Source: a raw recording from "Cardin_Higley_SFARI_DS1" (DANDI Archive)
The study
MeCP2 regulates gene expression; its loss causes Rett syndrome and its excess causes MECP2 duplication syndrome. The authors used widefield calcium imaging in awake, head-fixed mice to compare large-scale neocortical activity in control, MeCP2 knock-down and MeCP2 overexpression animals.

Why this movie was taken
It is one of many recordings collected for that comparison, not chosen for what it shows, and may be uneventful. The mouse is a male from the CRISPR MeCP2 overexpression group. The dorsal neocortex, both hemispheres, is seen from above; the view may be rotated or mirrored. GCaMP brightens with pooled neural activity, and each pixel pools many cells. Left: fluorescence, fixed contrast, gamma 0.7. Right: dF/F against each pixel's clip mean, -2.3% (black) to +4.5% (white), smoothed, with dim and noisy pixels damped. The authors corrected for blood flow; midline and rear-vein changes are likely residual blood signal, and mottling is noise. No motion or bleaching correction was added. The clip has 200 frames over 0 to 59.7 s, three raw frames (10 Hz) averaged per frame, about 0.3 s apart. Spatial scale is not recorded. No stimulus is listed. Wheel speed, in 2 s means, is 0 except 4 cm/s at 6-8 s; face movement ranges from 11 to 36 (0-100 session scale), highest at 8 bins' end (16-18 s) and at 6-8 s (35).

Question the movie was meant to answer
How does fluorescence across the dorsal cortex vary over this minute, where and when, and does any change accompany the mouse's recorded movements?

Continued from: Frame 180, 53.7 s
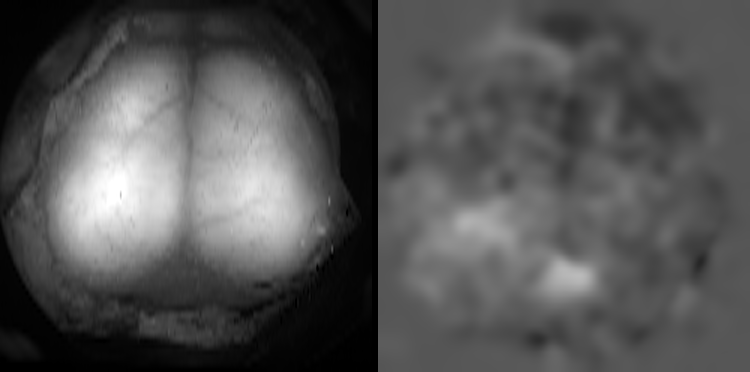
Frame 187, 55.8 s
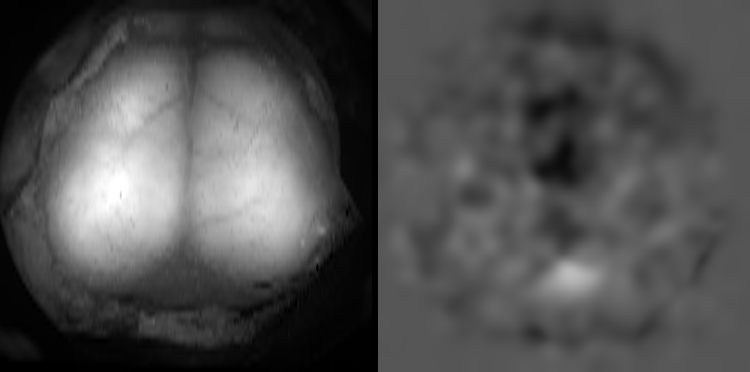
Neurons in posterolateral cortex of one hemisphere carry a local burst that the other side barely shares. The patch begun at 53.7 s fills out to a compact, fairly sharp-edged area by 54.0 s, roughly 2-3% above the mean, then fades at 54.3 s and is gone by 54.6 s. Its edges and posterior position make visual cortex likelier than the somatosensory areas I also offered. Local recurrent activity or input to one side, perhaps visual, could drive it; shared arousal alone would not explain the asymmetry. The rear-midline flash weakens as the patch peaks, so the two probably have different causes.

Middle cortex then falls below the mean around the midline at 54.6-55.5 s while lateral cortex stays near it, with the wheel still. By 55.8 s the midline dip is deep and irregular, and the rear midline flashes again. These opposite changes along the vessel suggest motion or blood signal, perhaps over a modest medial reduction in activity.

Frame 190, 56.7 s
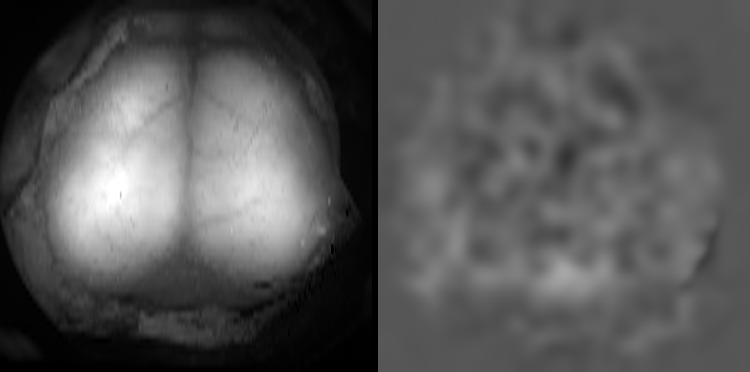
Neurons across both hemispheres become active together in an eleventh rise, among the strongest of the clip, with the wheel still. By 56.1 s, 0.3 s after the midline dip, pooled activity is roughly 3.5-4% above the mean over most middle and posterior cortex, about 2% in lateral areas on both sides and about 1.5% frontally. Some 1-2% remains at 56.4 s, spread fairly evenly across the two sides, and by 56.7 s the cortex is near the mean. This layout is broader than paired limb and trunk patches, so a shared thalamic or arousal volley, probably including visual and retrosplenial cortex, fits best.

The stepwise, bilateral decay suits falling neuronal calcium. However, the rear midline saturates at 56.1 s and is still about 3% up at 56.4 s, fading alongside the cortex, so motion or blood signal probably inflates the posterior peak and the decay alone does not separate the two. Middle cortex is less exposed, since a small in-plane shift changes it little. The dip and flash at 55.8 s again preceded a rise, so they may have marked a movement's onset, an option I omitted.

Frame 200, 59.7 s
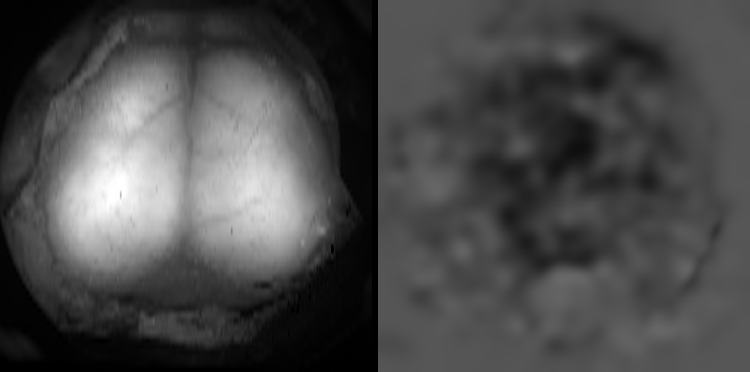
Neurons across both hemispheres settle back into a fluctuating low state after the eleventh rise, with the wheel still. Pooled activity in middle and frontal cortex falls below the mean by 57.3 s, partly recovers at 57.6 s and dips around the midline at 57.9-58.2 s. A weak bilateral rise of about 0.5-0.8% follows at 58.5 s and is gone by 58.8 s. By 59.7 s a broader deficit spans both hemispheres, while posterior and lateral cortex stay closer to the mean.

These swings are too quick for vessel dilation alone, so waning shared thalamic or arousal drive probably contributes; aliased heartbeat or breathing motion could mimic some of them. The narrow midline dip at 59.1 s is more likely vascular, and the dark frontal rim at 59.7 s suggests a small shift.

Over the minute, only one rise coincides with running, but pooled activity averaged over 2 s follows face movement closely (correlation about 0.8, still about 0.7 without the running bin). No cortex-wide rise above 1% falls in a bin of low face movement. Movement other than running, with its arousal, therefore probably accompanies most rises, though which leads cannot be told, and nothing here can be attributed to MeCP2.

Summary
Cortical neurons take up calcium when they fire, and GCaMP reports the pooled result. Callosal, thalamic and neuromodulatory inputs probably couple the two hemispheres. The cortex began in a low state (0.0 s), recovered partly by 1.5-4.5 s, then dipped again. A strong bilateral burst in middle cortex at 5.7-6.6 s roughly coincided with running, and a trough followed by 9.6-11.4 s. Ten more brief rises followed with the wheel still, beginning at 11.7, 16.2, 20.4, 24.0, 30.0, 36.0, 42.3, 45.3, 49.5 and 56.1 s. Paired mid-cortical patches dominated several (12.0, 24.0 and 30.3 s), while those at 42.6, 45.6, 49.8 and 56.1 s were broader. The 24.0 s rise had a larger, partly one-sided second stage at 25.2 s, and the 36.0 s burst left a moderate elevation until 38.7 s. Between rises, activity was mostly near or below the mean. One posterolateral burst at 54.0 s was largely one-sided. Rear-midline flashes show that motion or blood signal inflated some posterior peaks, but tiny in-plane shifts cannot explain most of the mid-cortical rises, and the constant edge mismatch at 0-5.4 s does not explain the opening low state.

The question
The movie answers this largely. Fluorescence varied mainly as brief, bilateral rises of roughly 1.5-4%, usually strongest in middle and posterior cortex and weakest frontally, separated by low periods. The strongest rise, at 5.7-6.6 s, roughly accompanied the only run. Running was not required for the other ten. Face movement is the closer companion: averaged over 2 s, pooled activity follows it with a correlation of about 0.8, and about 0.7 with the running bin left out. The three bins of highest face movement (6-8, 16-18 and 36-38 s) hold the three highest mean activities, and no cortex-wide rise above 1% falls in a bin of low face movement. Some strong rises, such as 45.6 and 56.1 s, came with only middling face movement. Movement means of 2 s cannot establish order, and body movement could also shift the brain or its blood, so amplitudes remain uncertain. Another session of this mouse and a control mouse show brief rises with the wheel still too; a few animals show nothing about MeCP2.

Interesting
First, rises recurred about every 3-7 s, often out of low states, and followed face movement. This could reflect repeated twitches and whisking with their arousal surges, since brief whisking without locomotion comes with whole-body twitches and pupil dilation in other mice (PMC13326863). I am fairly sure of the recurrence and the association, but not of cause. Full-rate face video, pupil and the separate haemodynamic channel would test it.

Second, the posterolateral burst at 53.7-54.3 s hardly involved the other hemisphere, fell in a bin of low face movement, and peaked as the rear-midline flash weakened. Posterolateral cortex on the same side also led at 46.5 and 50.7 s within bilateral rises. It could be local visual-area activity escaping callosal coupling. I am moderately sure it is neural and unsure of the area. Atlas registration, visual mapping and motion correction would help.

Third, the midline dipped relative to lateral cortex just before most rises; in seven of eleven the preceding frame is among the deepest tenth of the clip (for example 23.7, 35.7 and 55.8 s). The dips could mark movement onset, vascular change or reduced medial activity before recruitment. The rear flashes that follow could be draining veins emptying, as they do early in locomotion (PMC11931294). I am fairly sure the sequence recurs but not of its cause. Aligning the 10 Hz data to dip onset and comparing it with body video and a calcium-insensitive fluorophore would separate these.

